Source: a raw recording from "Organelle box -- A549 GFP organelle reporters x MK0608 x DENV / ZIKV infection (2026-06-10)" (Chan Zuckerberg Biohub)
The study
Live human A549 lung adenocarcinoma cells carrying a GFP organelle marker and an mCherry virus reporter were filmed with or without dengue or Zika virus, and with the replication inhibitor MK-0608 or its solvent DMSO. The collection allows organelles and reporter to be compared across these conditions.

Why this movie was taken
It is one of 16 fields of the dengue plus DMSO (vehicle) condition; it was not chosen for what it shows and may be uneventful. Top left: GFP-TOMM20, mitochondrial outer membrane (maximum projection, perhaps not the cells' whole depth). Top right: label-free phase, one plane. Bottom left: mCherry pAL40, a dengue infection sensor; from general knowledge, such sensors are anchored in the endoplasmic reticulum and move to the nucleus if the viral protease cuts them. Bottom right: merge, GFP green, mCherry magenta. Spinning-disk confocal, 0.352 µm per pixel. Four frames, at 0, 6, 12 and 18 h after the first; filming began a few hours after virus was added, dose not given. Cells can move, divide or detach unseen between frames. Contrast is fixed, gamma 0.7; bright parts can saturate. No bleaching, drift or focus correction was added.

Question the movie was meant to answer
Do the sensor's distribution, the mitochondria and the cells' appearance change over 18 h in the dengue-infected, vehicle-treated well, and if so, when and in which cells?

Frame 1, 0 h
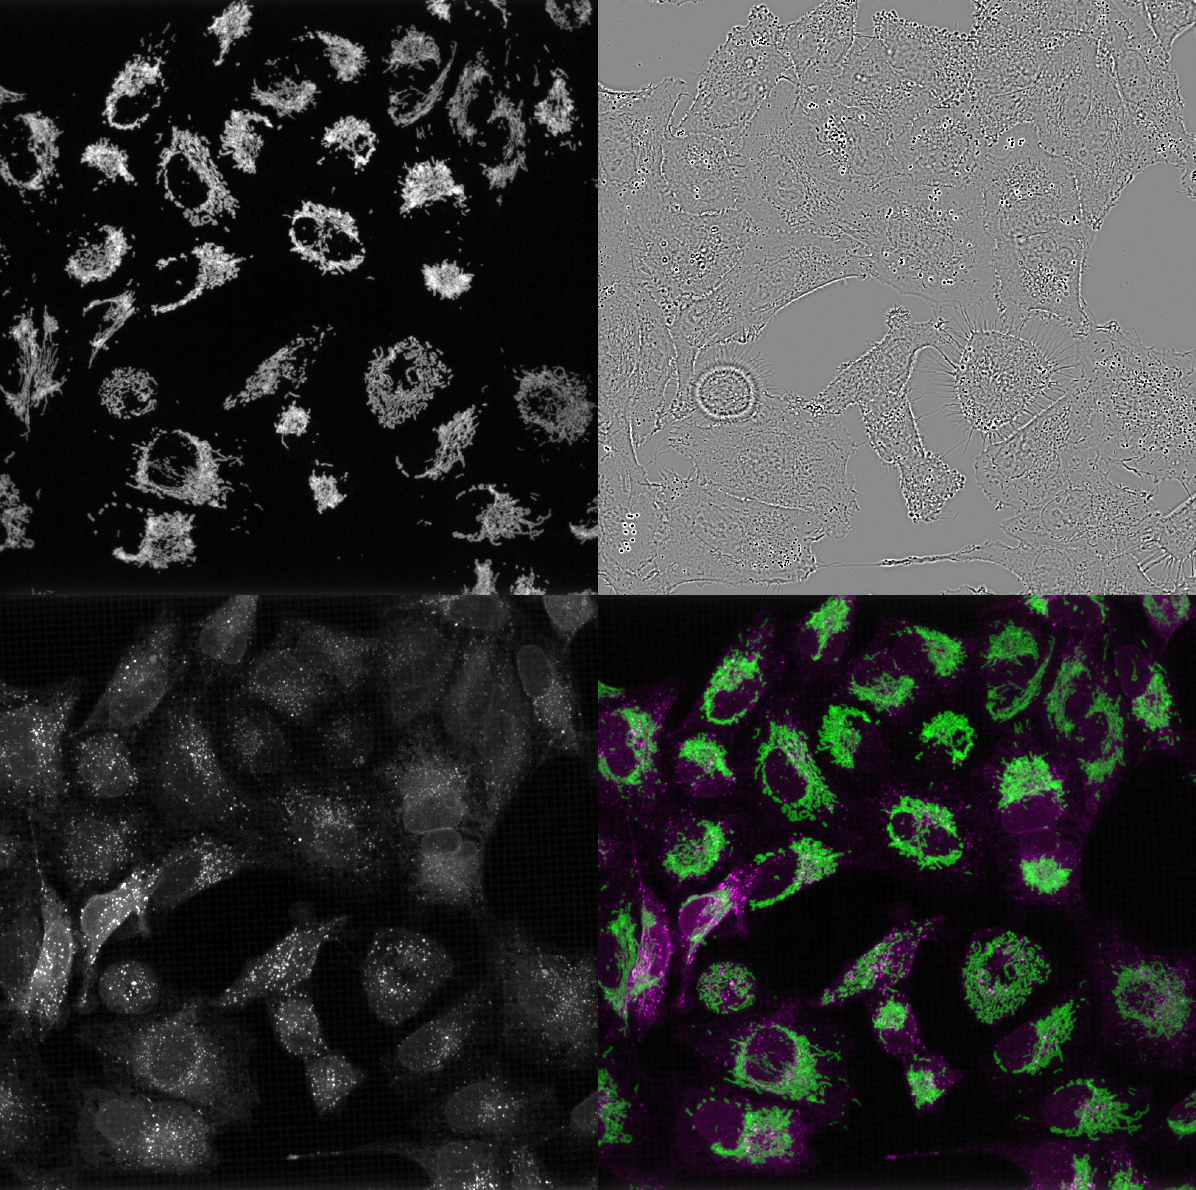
These A549 lung cells are a host for dengue virus, which enters by endocytosis and has its RNA translated at the endoplasmic reticulum (ER), where the viral protease NS2B-NS3 cuts the polyprotein. The pAL40 sensor presumably exploits that cut, like a published ER-anchored dengue reporter whose fluorescent protein is freed by the protease and moves to the nucleus (PMC9640912). DMSO leaves replication unblocked. TOMM20 adds a view of mitochondria; in A549 cells dengue protease is reported to cleave mitofusins and impair fusion (PMC4696832), while other work reports elongation.

At the start, the sensor looks intact: mCherry outlines many nuclear envelopes and, in well-spread cells, a reticular cytoplasm, as expected for the ER. Its level varies several-fold between cells, brightest in two elongated neighbours. Puncta are also present, perhaps endolysosomes or aggregates; uninfected cells have them too, so they are not made by infection. Several nuclei are faintly visible, but none clearly dominates its cell, so later calls need a marked nuclear rise.

The population is cycling. One refractile, round cell with dispersed mitochondria is probably mitotic, though rounding before death is possible. A second cell, fringed with retraction fibres, has no nuclear outline and a core free of mCherry and mitochondria, so it too is probably entering mitosis. A pair with abutting nuclei and mitochondria at opposite ends looks like recent daughters. Most other cells are spread, with tubular mitochondria around or beside the nucleus.

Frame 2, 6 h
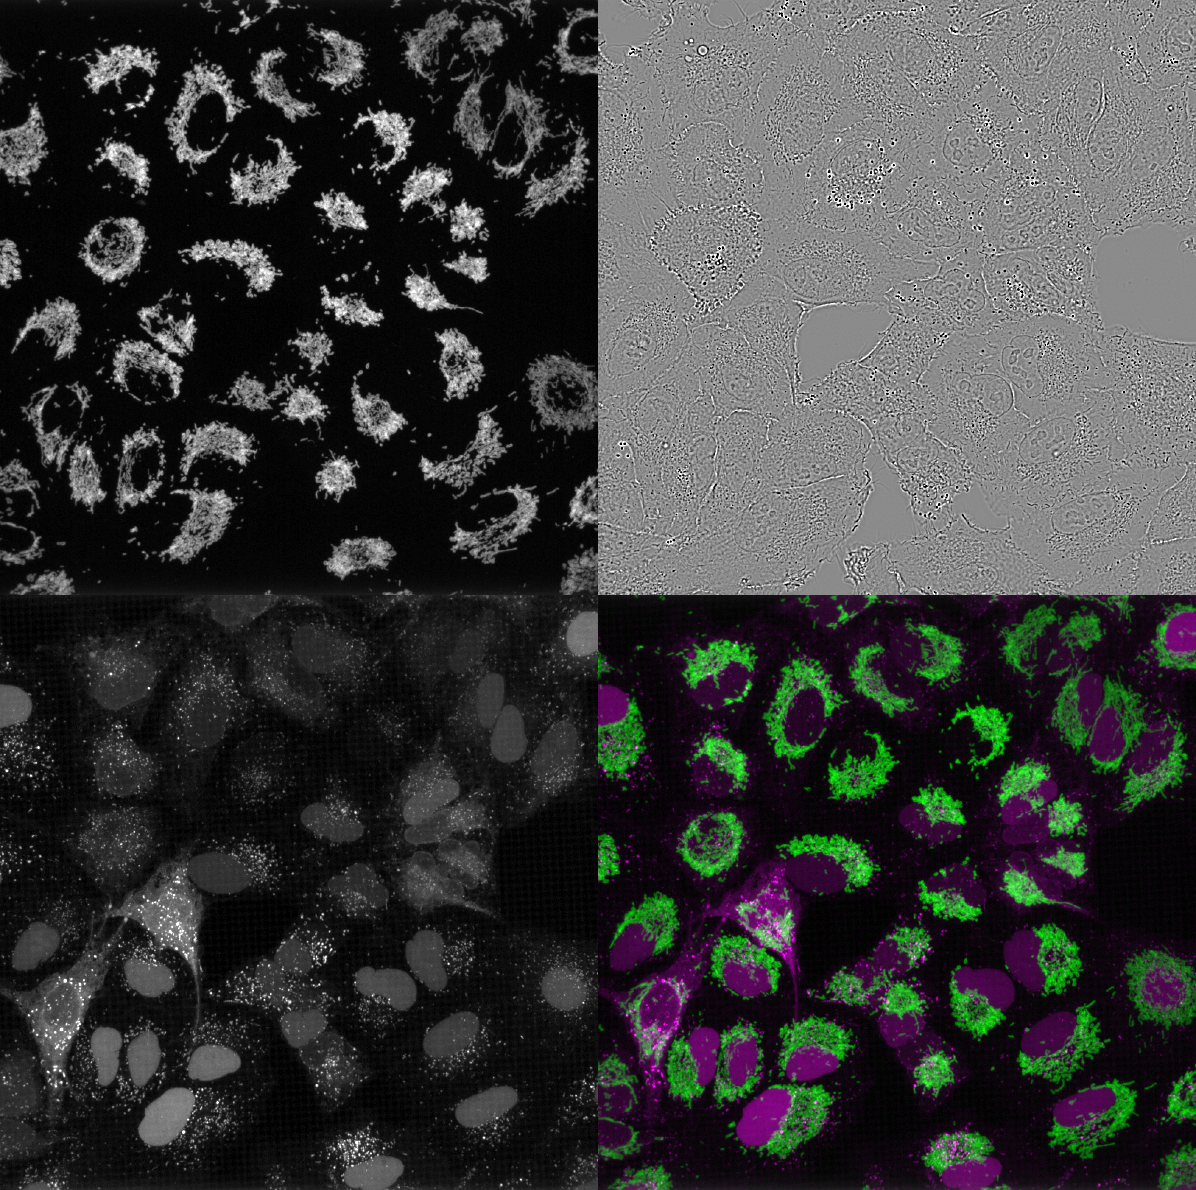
Dengue protease now appears active in much of the population: in many cells, especially in the lower half, mCherry fills the nucleus evenly and outshines a dimmed cytoplasm, the marked rise missing at 0 h. Presumably NS2B-NS3, made as viral RNA is translated at the ER, has cut the sensor and freed mCherry for nuclear import. The onset falls somewhere within these 6 h; a similar reporter in another cell line began to move about 8 h after dengue infection (PMC9640912). Uninfected fields show no such shift. Nuclear brightness also depends on sensor expression, so it does not measure viral load.

The response is uneven. Two very bright cells, probably the same neighbours as before, keep mCherry in the cytoplasm; they may be uninfected, delayed, or hold more sensor than the protease can cut. In a cluster of four at the right, one cell has begun to fill its nucleus while the other three remain hazy, so even touching neighbours are out of step. Puncta persist beside bright nuclei, suggesting a pool that cleavage does not release.

Mitochondria stay mostly tubular, many massed beside the nucleus, without clear fragmentation. Cells have become more numerous and filled gaps. Both cells suspected of mitosis are gone: two abutting, flat cells with nuclear mCherry lie where the fringed one was, and two adjacent nuclei near the round cell's place could be its daughters. Division thus seems compatible with infection, and protease activity has brought no obvious cell damage yet.

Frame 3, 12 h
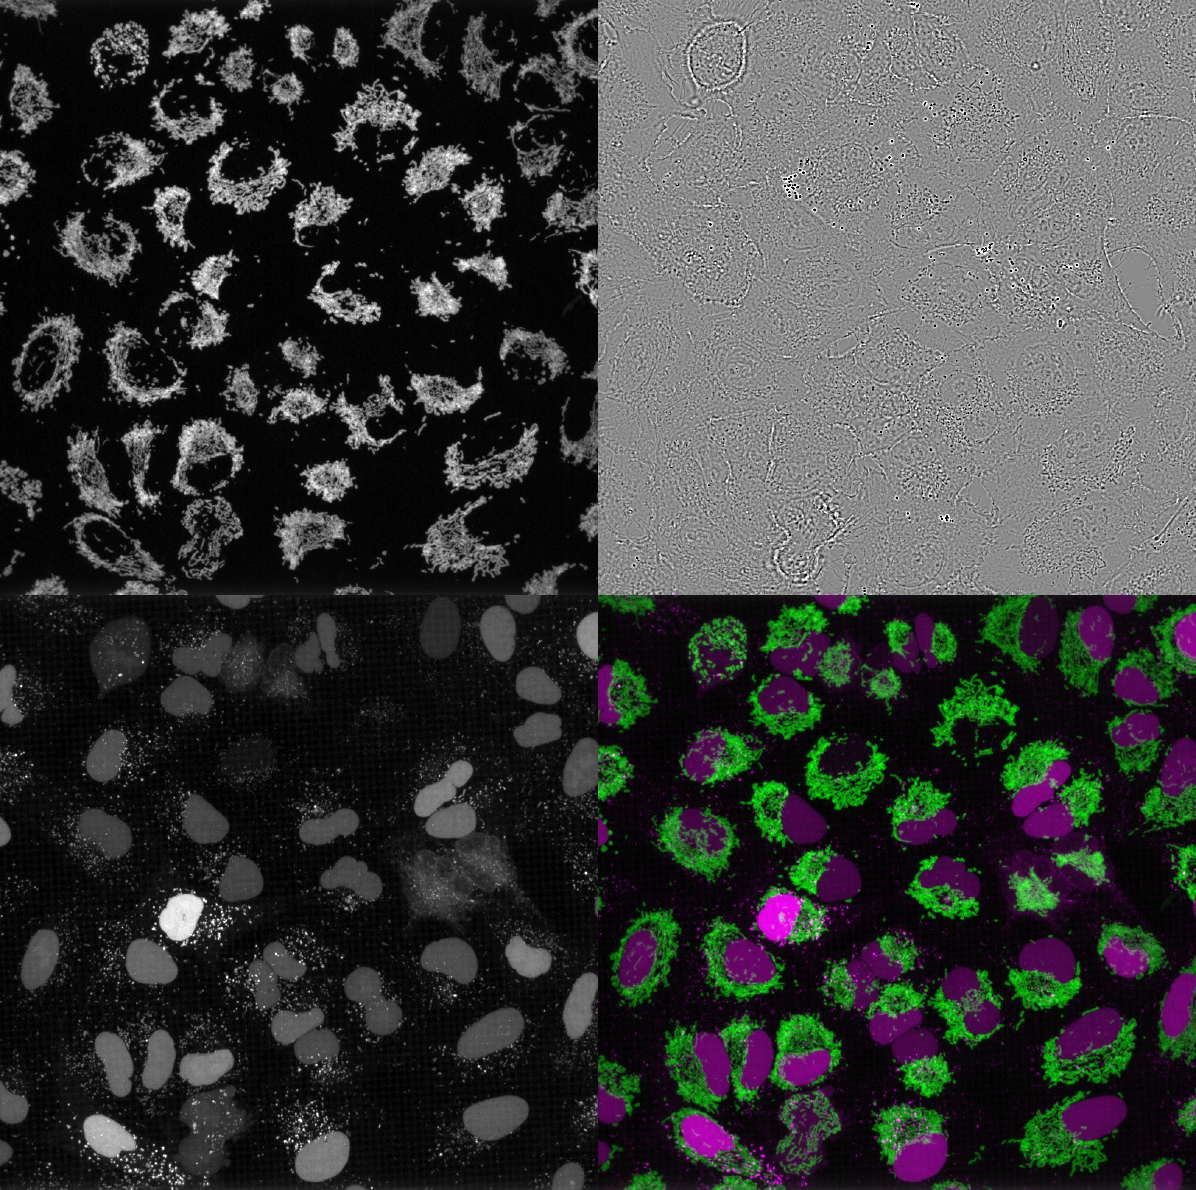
Sensor cleavage has now spread to nearly the whole population: in the upper half too, most cells with detectable mCherry concentrate it in the nucleus. The two strongest expressers probably converted as well, since their elongated, bright cytoplasm is gone and two exceptionally bright nuclei lie nearby. If these are the same cells, they were delayed, perhaps because abundant sensor takes longer to cut, rather than uninfected. In the right-hand cluster the second cell of the upper pair has caught up with its neighbour, while the lower two stay hazy, as does a small group at the top. A few very dim cells cannot be scored.

Division continues despite protease activity. A refractile, rounded cell with scattered mitochondria is probably mitotic, and a two-lobed cell at the bottom looks to be in cytokinesis; their diffuse mCherry may reflect nuclear envelope breakdown, not intact sensor.

Mitochondria remain mostly tubular. Many nuclei are indented or lobed, often beside massed mitochondria, and the filled nuclei make this easy to see. The shape is not new or tied to cleavage: some nuclei were already lobed at 0 and 6 h, the two hazy cells of the right-hand cluster have lobed nuclei, and so do some uninfected cells. The layer is nearly confluent, without obvious death.

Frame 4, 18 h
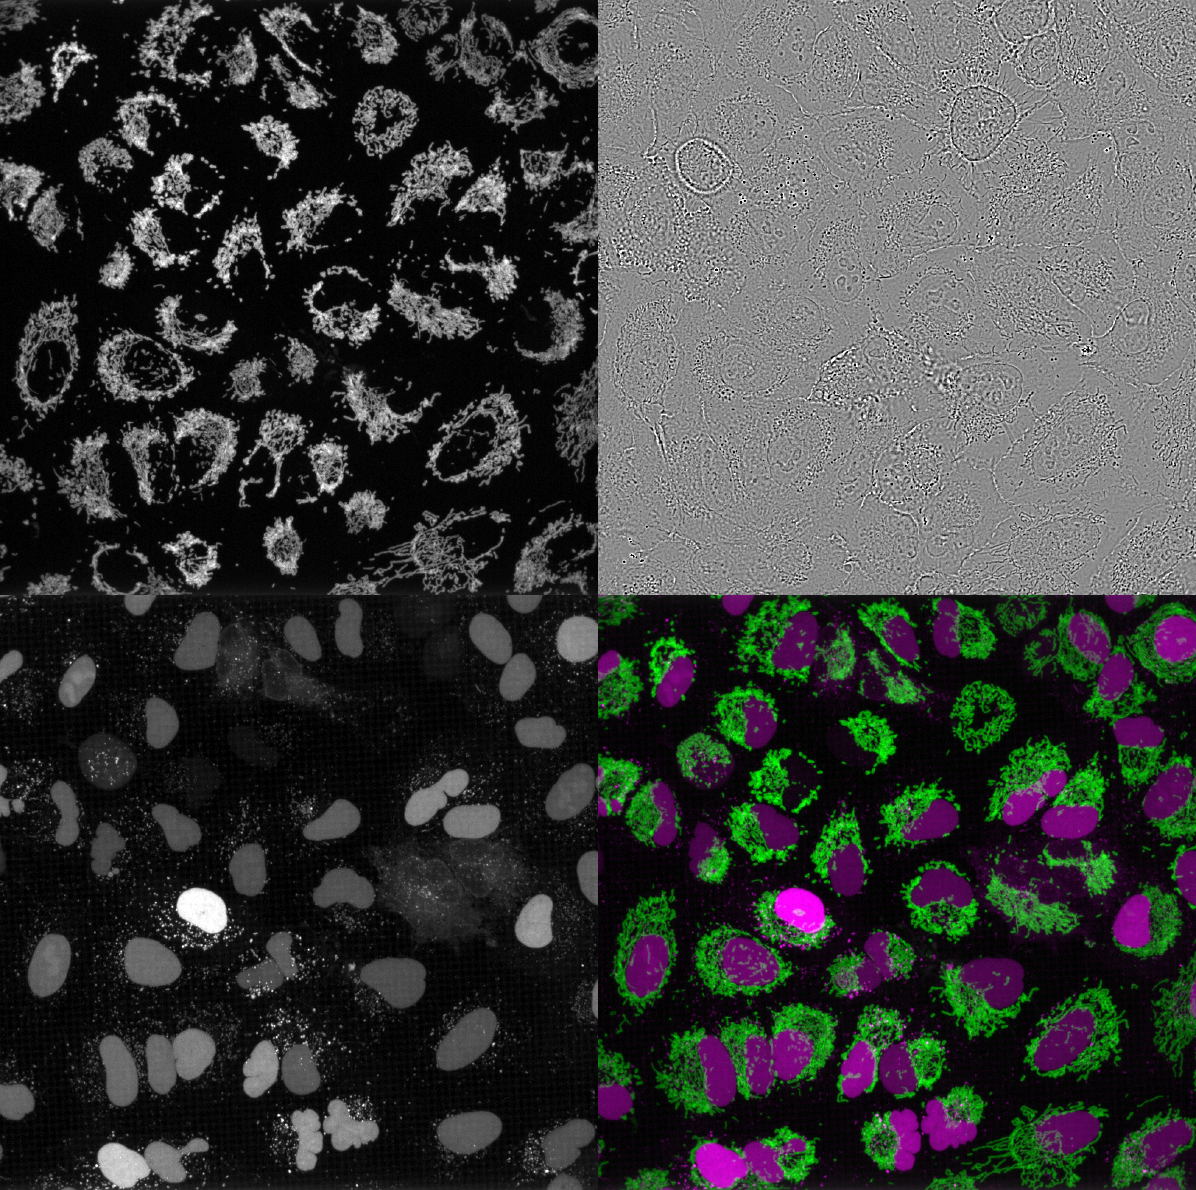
The spread of sensor cleavage has nearly stopped, because almost every scorable cell had already switched by 12 h, but the switched nuclei keep filling. Among nuclei matched by position, mCherry is typically about 15% brighter than at 12 h, while total mCherry in an uninfected field stays level. Cleaved mCherry is therefore probably still being added, which fits continuing NS2B-NS3 activity on newly made sensor. The last holdouts, two neighbours at the right and two cells at the top, still show cytoplasmic haze, so they are probably uninfected, late or weakly infected.

Division apparently continues. The earlier round cell and the two-lobed cell are gone, with flat cells bearing nuclear mCherry in their places, as expected if the reporter is re-imported after mitosis. One new refractile round cell has diffuse mCherry; another, fringed with retraction fibres, has too little to score. At the upper edge, a dim cell that had a clear mCherry-filled nucleus at 12 h has given way to two adjoining rounded cells with diffuse mCherry, probably new daughters. Two adjacent cells at the bottom have strongly lobed nuclei, lying where one smooth bright nucleus was at 12 h, so they may be sisters of a faulty division; their intact mitochondria argue against apoptosis.

Mitochondria remain tubular. One cell at the lower right extends unusually long tubules, but long tubules also occur in uninfected cells. Blurred granular material near the centre may be debris or an overlying cell; widespread death is not evident.

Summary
Dengue's protease NS2B-NS3, made when viral RNA is translated at the endoplasmic reticulum (ER), is expected to cut the membrane-anchored sensor and free its mCherry to enter the nucleus. At 0 h the A549 cells held mCherry in an ER-like pattern, as cytoplasmic haze with nuclear rims, and in puncta, with no marked nuclear accumulation. By 6 h many cells, especially in the lower half, had strongly nuclear mCherry, and by 12 h nearly all scorable cells did. At 18 h the exceptions were two neighbours at the right and two cells at the top. The brightest sensor expressers probably switched between 6 and 12 h. From 12 to 18 h few further cells switched, but nuclei typically brightened by about 15%, so cleaved mCherry was probably still being added. DMSO leaves viral replication unblocked, so the spread fits cells reaching detectable protease activity at different times. Meanwhile, cells apparently kept dividing and the layer became nearly confluent. Mitochondria stayed largely tubular around or beside the nucleus, without obvious widespread death.

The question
Sensor redistribution is clear: it begins between 0 and 6 h in many cells, especially in the lower half, and reaches most others by 12 h, with the right-hand pair and two cells at the top still hazy at 18 h. Very dim cells cannot be scored. It depends on infection: two uninfected DMSO fields keep cytoplasmic haze and puncta through 18 h with no nuclear shift. In two dengue fields with MK-0608 the shift is later, with almost no marked nuclei at 6 h, many at 12 h and most by 18 h, so inhibiting replication appears to delay cleavage rather than prevent it; these are few fields from one well per condition. Mitochondria show no consistent change by eye beyond shape differences between cells and dispersal in rounded cells; subtle changes would need measurement. Cell appearance changes mainly through crowding, transient rounding and division, and lobed nuclei, which also occur without infection. Six-hour gaps prevent exact onset times and secure tracking.

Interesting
First, touching cells at the right switch out of step. Two abutting cells at 0 h may have divided into the four seen by 6 h, when one of the upper pair is already nuclear and its neighbour hazy; by 12 h both are nuclear, while the lower pair stays hazy to 18 h. Sisters may inherit infection or its absence, with timing differing within a pair. The lineage is a guess; frequent imaging with viral RNA or NS3 staining would test it.

Second, cytoplasmic mCherry puncta persist beside nuclei filled with the reporter. They are also present in uninfected cells, so infection does not create them. They could be sensor inaccessible to protease, or lysosomes holding mCherry, which resists degradation; LAMP1 and ER co-labelling, plus an uncleavable sensor, would separate these.

Third, two adjacent cells have strongly lobed nuclei at 18 h where one smooth nucleus lay at 12 h, suggesting a faulty division. Milder lobing is present from 0 h, in cells with uncleaved sensor and in uninfected fields, so a dengue link is weak. Whether infection makes it commoner needs counts with a nuclear stain in every condition, because mCherry fills the nucleus only after cleavage.

